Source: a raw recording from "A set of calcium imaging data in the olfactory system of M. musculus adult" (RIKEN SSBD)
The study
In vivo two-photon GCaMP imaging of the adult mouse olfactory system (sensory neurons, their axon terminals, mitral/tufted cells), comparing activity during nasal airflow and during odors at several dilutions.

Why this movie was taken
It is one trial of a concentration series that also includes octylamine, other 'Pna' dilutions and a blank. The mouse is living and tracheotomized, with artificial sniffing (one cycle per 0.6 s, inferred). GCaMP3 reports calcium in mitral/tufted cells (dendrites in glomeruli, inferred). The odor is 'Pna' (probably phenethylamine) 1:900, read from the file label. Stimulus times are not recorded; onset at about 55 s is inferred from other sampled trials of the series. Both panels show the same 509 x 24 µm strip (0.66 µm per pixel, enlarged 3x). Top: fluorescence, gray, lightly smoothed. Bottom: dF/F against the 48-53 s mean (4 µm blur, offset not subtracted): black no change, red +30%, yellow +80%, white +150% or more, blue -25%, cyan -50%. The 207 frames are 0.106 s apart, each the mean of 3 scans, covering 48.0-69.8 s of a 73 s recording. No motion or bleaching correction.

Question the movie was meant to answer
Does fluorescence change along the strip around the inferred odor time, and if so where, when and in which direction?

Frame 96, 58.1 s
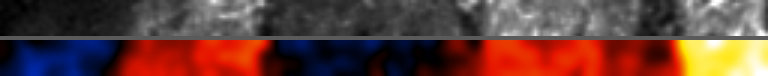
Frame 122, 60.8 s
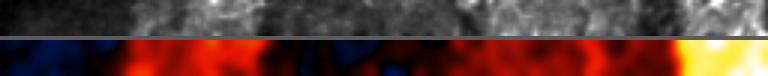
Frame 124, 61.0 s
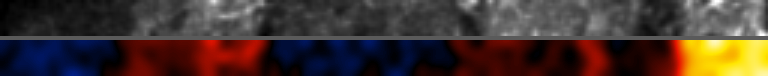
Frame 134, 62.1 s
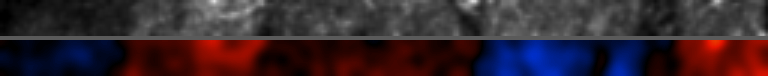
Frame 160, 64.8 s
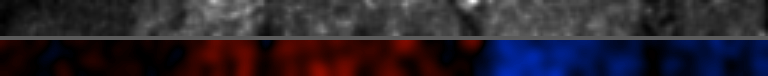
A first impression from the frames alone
Excitation fails early, then gives way to a deficit with muted sniff pulses. Measured in the notes: this glomerulus reaches about 70% by the second or third sniff and still peaks at 36-41% up to 60.2 s. The 60.7 s inhalation then gives only 18%, while the end glomerulus still reaches 116% and the 85 µm glomerulus 26%. It then falls 10-17% below baseline, with pulses less than half their pre-odor size. Its decline is proportionally steeper than the end glomerulus's and comes about 0.5 s before that one collapses. Inference: lateral or intraglomerular inhibition may overtake a weakening input, or the input may cross a threshold. A later deficit from drift is possible because the blank also drifts here, but drift does not easily explain the failure of one inhalation's pulse.

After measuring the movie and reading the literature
Stronger odor cuts one glomerulus's response shorter
In one olfactory-bulb glomerulus of one mouse, with one trial per dose, a weaker dose of an odor raised activity for about six seconds but a ninefold stronger dose for only about one; in both trials brightness then sank below rest and, for about four seconds after the odor, the small pulses following each artificial sniff were about half their usual size.

The cause of this effect could not be tested: there is no sensory-terminal imaging, drug block, stimulus trace or repeat trial, and everything below concerns one glomerulus in one mouse.

Under Pna 1:900 the widest glomerulus is excited for about six seconds and then enters a deficit. Its sniff peaks reach 68%, settle at 38-43%, fall to 16% at 60.7 s and lie near -10% at 62-65 s. Pulses after each artificial sniff shrink to 0.46 of their pre-odor size at 62-66 s, in every sub-strip. Frame averaging, saturation and lateral drift do not account for this. The first reader's numbers are right.

Two emphases need changing. The 60.7 s failure is not singular: the peak fell almost as far at 58.4 s. And it may not precede odor withdrawal, because in the same sniff the suppressed leftmost glomerulus is released and the end glomerulus's trough deepens.

The other trials are more informative. At ninefold higher dose this glomerulus peaks at only 25% and is below baseline by 57 s, and the pulses are again small after odor (0.44). So deficit with muted pulses occurs in 2 of 2 Pna trials, and in neither octylamine trial nor the blank (0.98). Earlier failure at higher dose speaks against simple weakening of input. It is not a rule for this field, however: only 2 of 6 excited glomerulus-odor pairs collapse earlier at the higher dose, three go the other way, and a lasting deficit with muted pulses is clear in 1 of 6. After 67 s the deficit is within blank drift.

A lasting local loss of drive, by sensory adaptation or inhibition inside the glomerulus, is my preferred account (about 50%), because the deficit persists while neighbours are back at baseline or rebounding. Several measurements favour inhibition from elsewhere instead (about 30%). Octylamine suppresses this glomerulus at once without exciting it; the 85 µm glomerulus turns from excitation to suppression under octylamine but recovers when odor ends; and the leftmost glomerulus has reduced pulses after Pna 1:100 (0.69) without ever being excited. Trial order and prior exposure may also differ between doses.

The nearest paper I opened, PMC8059884, already reports glutamate input turning from steady to strongly adapting with dose, and suppression that mirrors reduced input. PMC11908152 reports common rise-then-fall dose curves. What remains as possibly new is the loss of airflow-locked pulses for about four seconds after the odor. The source paper was not readable and may plot it. I score this as a new case of a known kind.

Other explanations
(1) Inhibition from other glomeruli (about 30%, may add). For: stronger dose suppresses sooner; octylamine suppresses from onset; the 85 µm glomerulus recovers at odor end. Against: in the wide glomerulus the deficit outlasts the end glomerulus's activity and the release of the middle one; sources outside the strip are unseen.
(2) Weak input crossing a threshold as odor fades (about 10% alone; likely contributes to the 60.7 s drop). For: simultaneous release of the leftmost glomerulus. Against: stronger odor fails sooner, and a deficit with halved pulses is not a return to baseline.
(3) Odor acting against its receptor: inside the first account, not separable.
(4) Drift, bleaching or focus (about 5% for 62-66 s). For: blank level wanders from about +10 to -9%, and one neighbouring part of this glomerulus (right edge) has smaller blank pulses (0.75, p=0.02). Against: main-body blank pulses 0.98; shift at most 0.3 px.
(5) Sniff pump failure (under 2%): 85 µm and middle glomeruli keep or enlarge their pulses at the 0.60 s interval.

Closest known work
Nearest: PMC8059884 (opened, passages), glutamate signals on mouse mitral/tufted dendrites. Same: inhalation transients steady at low dose become highly adapting at higher dose in many pairs; 3.5% of pairs biphasic; mitral/tufted suppression often accompanies reduced glutamate, which the authors attribute to OSN adaptation, receptor inhibition or loss of external tufted drive. Differs: passages read score suppression only to 0.5 s after odor and do not describe lasting loss of airflow pulses. That is what is left as new.
PMC11908152 (opened, passages): nearly half of mitral/tufted glomeruli rise then fall with concentration, explained by intra- and interglomerular inhibition. Differs: awake mice, and the authors say the fall is not rapid adaptation.
PMC12236928 (opened, passages): earlier-activated glomeruli suppress later ones, for over 180 ms; shown on a far shorter scale.
PMC4672005 (opened, passages): dose and adaptation dependence of mitral/tufted firing.
PMC4585128 (opened, passages and abstract): habituation after 30 s odor reflects reduced peripheral input.
PMC7335155 (not opened, search text): antagonism in sensory neurons with odor mixtures.

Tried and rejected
Drift, saturation, repeated frames; pump failure; averaging and spatial patchiness. Uniqueness of the 60.7 s failure rejected (58.4 s drop nearly equal). Failure clearly before odor offset not upheld. A general rule that stronger odor shortens responses rejected: 2 of 6 pairs. Deficit after 67 s not separable from blank drift. Lowest Pna dose not available. Search limit reached at a check.

